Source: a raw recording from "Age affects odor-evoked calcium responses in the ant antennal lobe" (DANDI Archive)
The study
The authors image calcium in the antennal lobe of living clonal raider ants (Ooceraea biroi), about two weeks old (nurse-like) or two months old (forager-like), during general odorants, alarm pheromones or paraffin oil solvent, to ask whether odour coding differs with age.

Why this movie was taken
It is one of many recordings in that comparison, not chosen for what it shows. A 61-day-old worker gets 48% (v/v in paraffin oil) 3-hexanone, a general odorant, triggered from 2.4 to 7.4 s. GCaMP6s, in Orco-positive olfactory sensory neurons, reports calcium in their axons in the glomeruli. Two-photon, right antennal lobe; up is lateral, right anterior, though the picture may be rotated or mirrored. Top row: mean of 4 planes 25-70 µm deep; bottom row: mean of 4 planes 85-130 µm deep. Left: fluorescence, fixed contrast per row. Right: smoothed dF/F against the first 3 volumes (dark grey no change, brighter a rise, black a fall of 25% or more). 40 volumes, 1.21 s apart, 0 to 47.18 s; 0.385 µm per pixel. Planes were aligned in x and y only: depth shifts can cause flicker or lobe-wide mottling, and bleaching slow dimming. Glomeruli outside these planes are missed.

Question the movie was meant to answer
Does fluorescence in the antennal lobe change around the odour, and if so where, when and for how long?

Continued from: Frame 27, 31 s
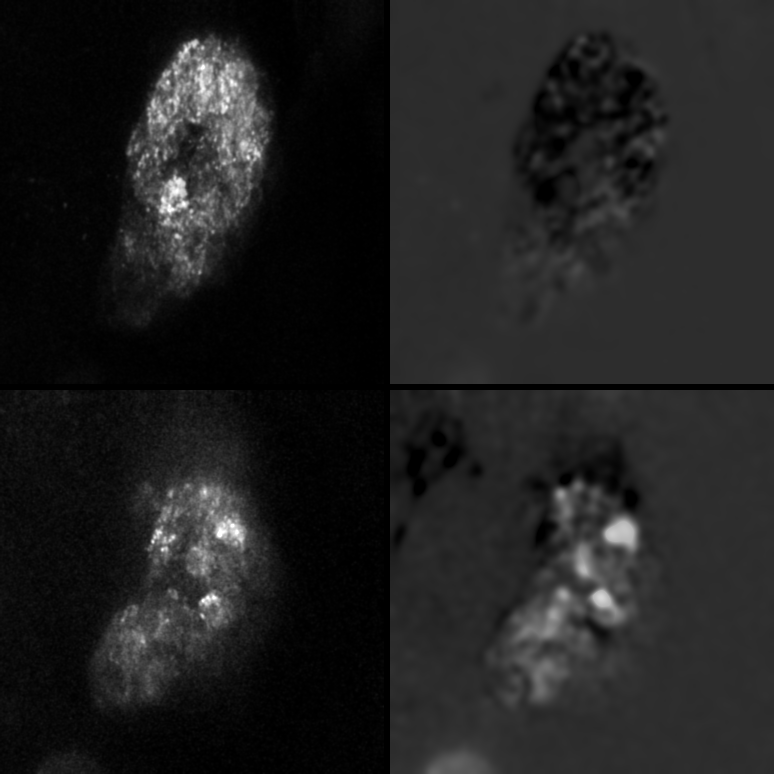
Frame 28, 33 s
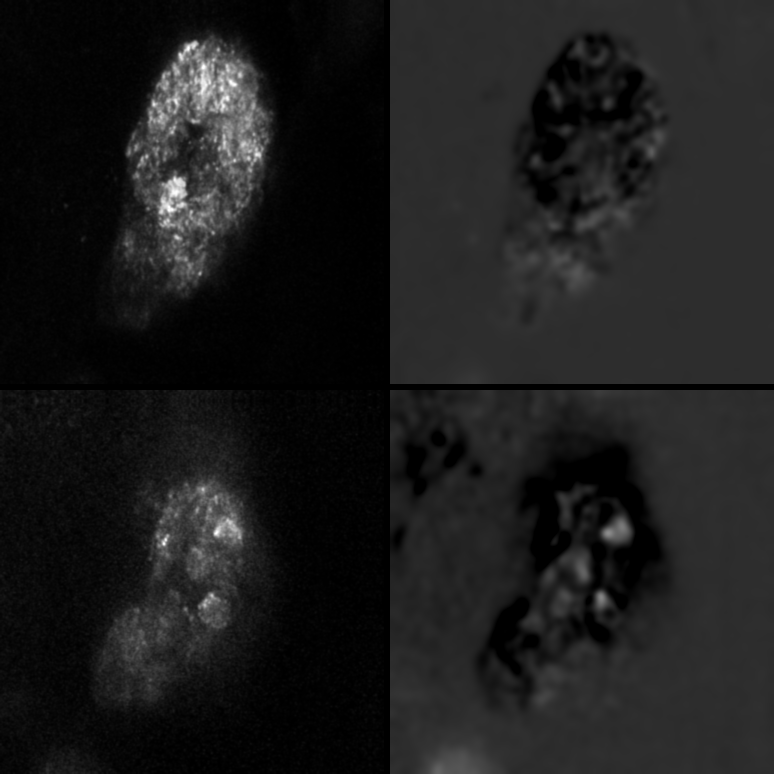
The deep antennal lobe has probably shifted in depth again, so its sudden loss of signal at 33 s should not be read as the odour response ending. The compact glomerulus and its neighbours stay nearly in place, yet the deep terminals dim together, the large domain blurs and the neighbouring rounded unit shows a fuller outline, as in the earlier jolts. The false falls extend into the haze just outside the lobe, where few terminals lie, which points to a changed optical section. The bright resting puncta, which barely responded to odour, lose brightness as well. A calcium decline this broad within one volume would also be fast for GCaMP6s.

The compact glomerulus and the bright spot in the rounded unit still stand out about equally, with a weaker rise in the central patch. Lingering input is therefore plausible about 25 s after the trigger, but its strength cannot be compared with 31 s.

Shallow terminals hold position while their speckled falls reshuffle; the faint rise toward the large domain strengthens slightly, too little to separate input from depth change.

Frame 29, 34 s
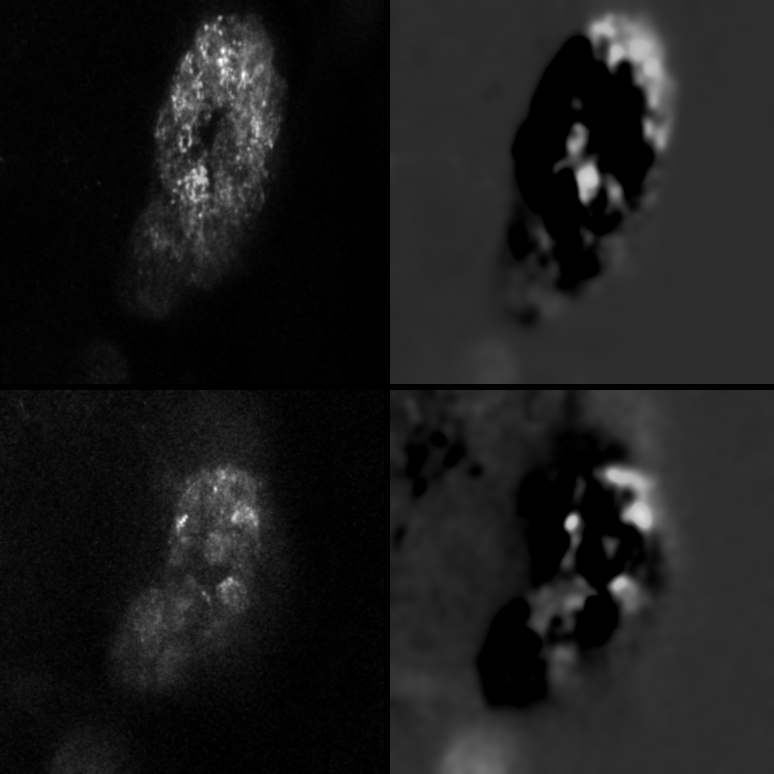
The whole brain has jumped a third time, so sensory input cannot be read in this volume. Shallow and deep terminals slide the same way by similar amounts, so this jump probably began before or early in the scan rather than partway through it. Displacements at 24, 28-29 and now 34 s suggest a recurring body or gut movement, though three are too few to establish a rhythm.

The apparent responses again follow anatomy. The shallow puncta cluster lands in the former dim core, the deep resting puncta make the central spot, and the compact glomerulus and neighbouring rounded unit carry their brightness onto new ground. The black areas include terrain vacated by the large domain, not inhibition.

Shallow terminals also dim and look more coarsely punctate, so depth probably changed too. The deep dimming at 33 s may have been the start of this movement, which further weakens any reading of it as the odour response ending.

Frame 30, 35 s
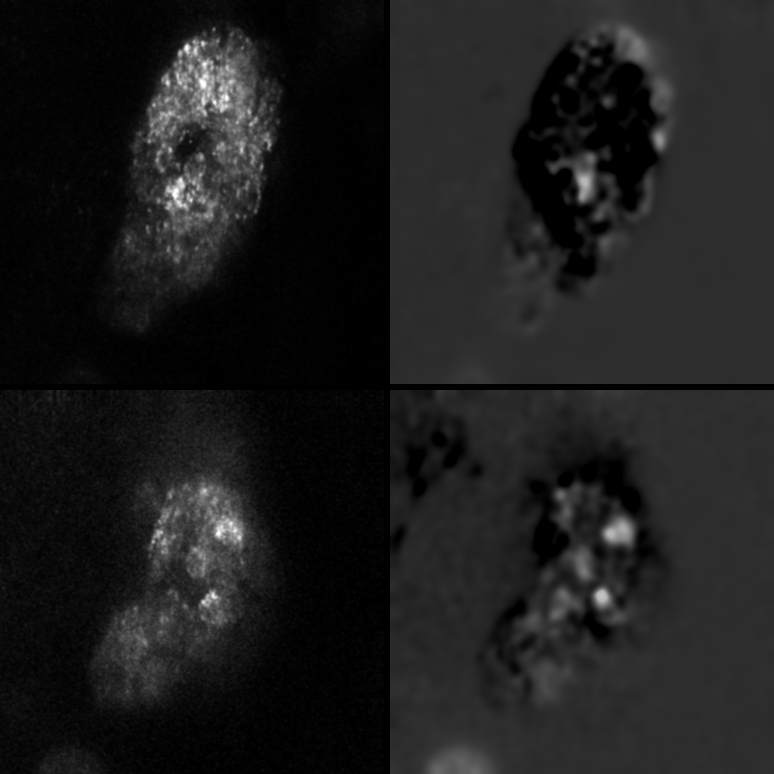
The antennal lobe has slid most of the way back, and deep sensory terminals again show an odour-compatible rise about 28 s after the trigger ended. The large false falls over the large domain mostly vanish as its terminals refill that ground, and the compact glomerulus is raised again at its own site. This third recovery of the same patch makes lasting raised calcium there more convincing, and favours movement over a lost response at 33 s.

The bright spot in the neighbouring rounded unit is now at least as strong, but it again borders a dark flank, so its rise is less secure. The central patch is weakly raised and the large domain shows no net rise. Dark margins, missing thin processes and the persistent outside structure show that alignment and depth remain imperfect, so the weaker late rises cannot be taken as a measured calcium decline.

Shallow terminals still overlie the wrong tissue: the puncta cluster leaves a false central rise amid broad falls, and the puncta look stretched, as if the brain moved while those planes were scanned. These falls do not indicate inhibition.

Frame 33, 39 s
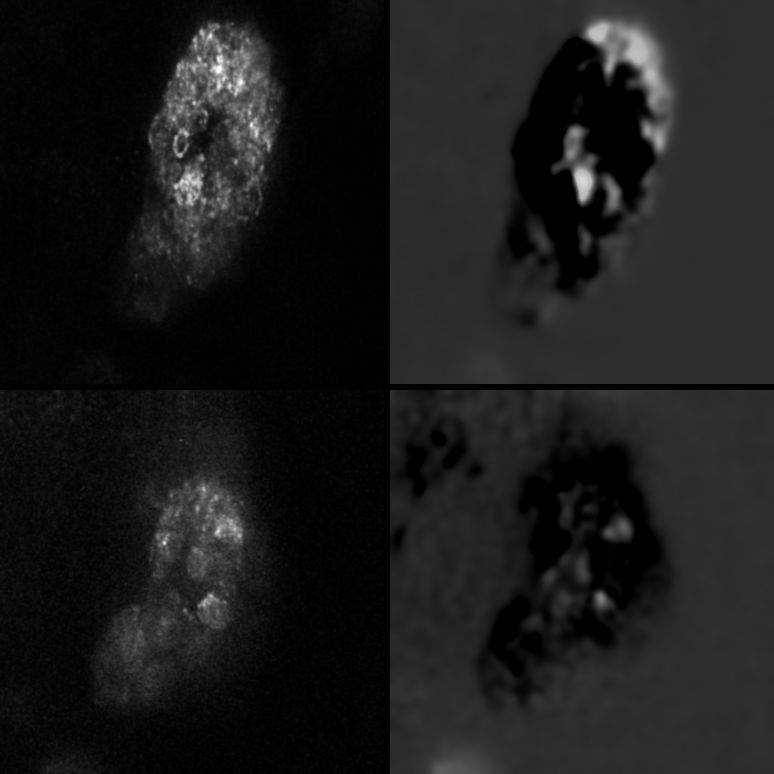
For two volumes the antennal lobe settled near its baseline position, and the deep sensory terminals still held an odour-compatible rise at 36-38 s, about 30 s after the trigger ended. The compact glomerulus and the spot in the neighbouring rounded unit stand out most, so raised calcium in the compact glomerulus looks prolonged. Its rise is nevertheless about half that at 23 s and slips a little between these two volumes; the bright resting puncta have dimmed as well, so a changed section could account for part of this. The rounded unit keeps its dark flank and remains ambiguous. The large domain's weak rise has almost gone by 38 s.

At 39 s the brain jumps a fourth time. Shallow terminals slide, bringing a false edge rise and the puncta cluster back into the dim core, while small rings sharpen beside it, indicating a new optical section. Deep terminals stay nearly in place but dim together, and the rounded unit regains its fuller outline, as at 33 s. A brief jump mostly relaxing before the deep planes were scanned could explain both. The broad falls are therefore neither inhibition nor a reliable end to the response.

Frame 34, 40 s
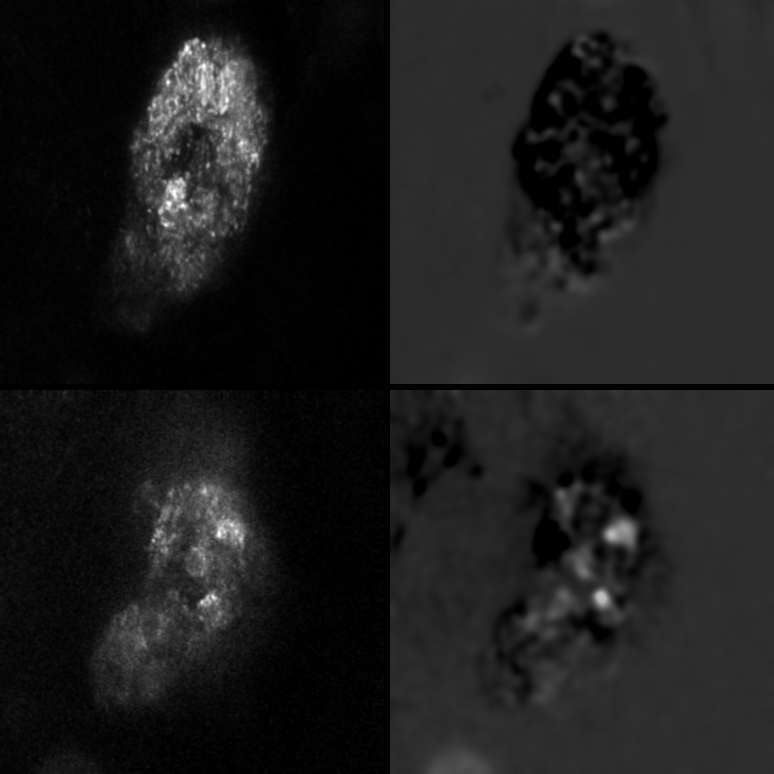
The antennal lobe has mostly settled from its fourth jump, and deep sensory terminals again show an odour-compatible rise about 33 s after the trigger ended. The compact glomerulus brightens again at its own site, with a weaker rise in the central patch; the large domain shows only small mixed rises and falls. Because the deep terminals barely slid, this recovery within one volume fits a brief depth change at 39 s better than calcium falling and rebounding without a second pulse.

The neighbouring rounded unit loses its full outline and again pairs a bright spot, now the strongest rise in the lobe, with a dark flank. That pattern follows the optical section, so I still would not count its rise as secure input.

Shallow terminals slide back, the small rings vanish, and the puncta cluster leaves the dim core, removing the false edge and central rises. Widespread speckled falls remain across the dense terminals, whose puncta look stretched; residual movement and altered depth explain these better than inhibition.

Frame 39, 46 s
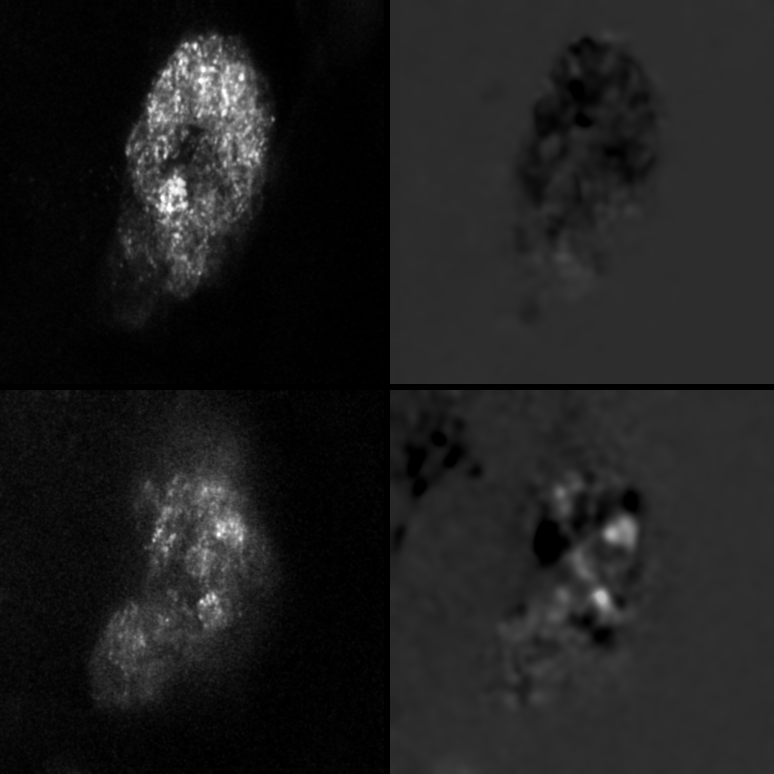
Sensory terminals in the deep lobe still hold an odour-compatible rise almost 39 s after the trigger ended, now in few places. The compact glomerulus stays raised, while the bright spot in the neighbouring rounded unit is stronger. At 44 s the compact glomerulus drops to about half its rise, the large domain goes negative and dark margins surround the deep terminals. That brief, shared dimming recovers by 45-46 s, so a small depth shift explains it better than falling calcium.

The volumes at 42 and 46 s are aligned similarly well and compare best. The compact glomerulus barely differs between them, and in both the central patch joins the bright spot as a strip, so part of the earlier elongated input probably persists. The spot's dark flank remains, leaving its strength uncertain. The large domain is close to baseline in both. The bright resting puncta, which barely responded to odour, stay about a third below baseline, and the structure outside the lobe fades between the two, so the deep section still differs from the one at rest.

Shallow falls ease at 41-42 s, return at 44-45 s and ease again, too reversible with movement to suggest inhibition. Residual mismatch or bleaching may cause the remaining dimming.

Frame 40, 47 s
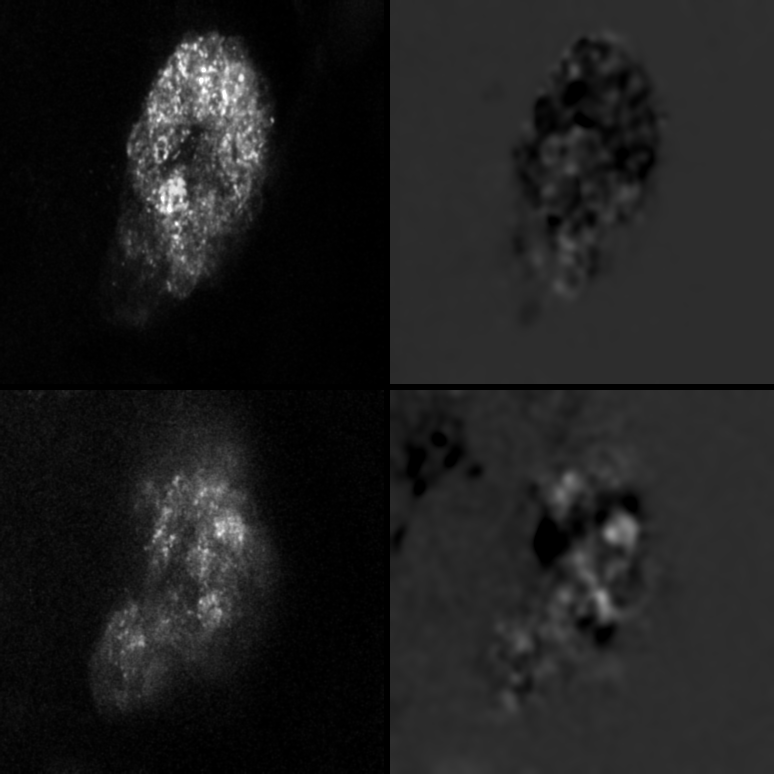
Sensory terminals in the deep lobe still hold an odour-compatible rise as the recording ends, almost 40 s after the trigger, so the full duration of the response is unknown. The compact glomerulus changes little from 46 s, and the strip toward the neighbouring rounded unit persists. That unit's bright spot dims and lengthens beside its dark flank, while the large domain stays near baseline with mixed small rises and falls and the patch at the lobe's end strengthens slightly. Without a second pulse, changes this mixed over one volume fit movement better than new or lost input.

Shallow terminals support that reading: the small ring beside the puncta cluster is sharp again, so the shallow planes now cut a section much like that at 23 s, and the mottling coarsens without a coherent response.

Overall, 3-hexanone drove a selective deep input that climbed steeply within about 2.5 s of the trigger, came close to its peak by 7-8 s and outlasted the pulse most convincingly in the compact glomerulus. There the rise is now about a third of that at 23 s, but the barely responding resting puncta have dimmed by a similar fraction, so depth or bleaching may explain much of the loss. Lingering odour or continued firing could sustain what remains, and one trial cannot address age.

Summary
Orco-positive sensory neurons carry odour signals from the antenna into antennal lobe glomeruli. Calcium entering their terminals brightens GCaMP6s, reporting sensory input rather than lobe output. Deep terminals stayed near baseline until the trigger (2.4 s), rose faintly at 3.6 s, climbed steeply by 4.8-6 s and peaked near 8.5 s. The rise resolved into several glomerulus-sized units, strongest in a compact glomerulus and an elongated neighbour. It held nearly level to about 10 s, then receded unevenly, with the large domain fading most by 19 s. Most shallow terminals showed no coherent response.

From 24 s the brain repeatedly jumped, by about 7-15 µm, creating false rises and falls (24-25, 28-30, 33-35, 39 s). A weaker rise reappeared whenever the lobe settled. At 47 s the compact glomerulus was still raised, at about a third of its 23 s level, and the large domain was back near baseline. The shallow planes then matched their 23 s section, but the deep resting puncta, which barely responded to odour, had dimmed by about the same fraction as the compact glomerulus. The late loss may therefore be largely depth change or bleaching, and it cannot be called a calcium decline with confidence.

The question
Yes, partly answered. Fluorescence rises in the deep antennal lobe, in the compact glomerulus, its elongated neighbour, a patch at the lobe's end and parts of the large domain. The flat baseline (0-2.4 s) and the volumes from 3.6 to 7.3 s show place and onset clearly. The early decline at 10-23 s is readable, though depth drift contributes. Duration is uncertain: the compact glomerulus stays raised to 47 s, beyond which nothing was recorded, and the jumps make 24-25, 28-30, 33-35 and 39 s unreliable. A second 3-hexanone recording of the same ant, without such jumps, supports a long response: a glomerulus in the matching place is also still raised at 47 s. A faint rise, under about 10%, appears around the odour in shallow terminals near the large domain and may be weak input or out-of-focus deep signal. One ant without a solvent control cannot address age.

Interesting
1. Glomeruli recover at different rates: by 19-23 s the large domain has faded while the compact glomerulus has barely changed. Higher-affinity receptors responding to residual 3-hexanone, or prolonged firing, could explain this; indicator saturation could exaggerate it. Moderately sure of the difference, not its cause. Test with a concentration series, a photoionisation detector at the antenna and single-sensillum recordings.

2. The brain jumped around 24, 28-29, 33-34 and 39 s, with a slight deep dimming at 44 s, and not earlier. Spacing near 5 s suggests gut or muscle activity. An odour link is doubtful: the same ant made similar jumps of about 10 µm in a propionic acid recording, the first before the odour and at irregular intervals, and none in its other 3-hexanone recording. Movement is near certain; its source and rhythm are speculative. Test by filming mouthparts, antennae and abdomen during odour and solvent trials.

3. Input was largely confined to deep planes, while the shallow lobe and the deep bright puncta responded little. Receptor types tuned to this ketone may project to particular glomerular clusters; in the ant Camponotus fellah, aliphatic odours including ketones activated particular clusters of glomeruli, recorded in projection neurons (PMC2841603). Moderately sure for this trial. Test with volumetric imaging corrected for depth motion, a broader odour panel and anatomical registration across ants.

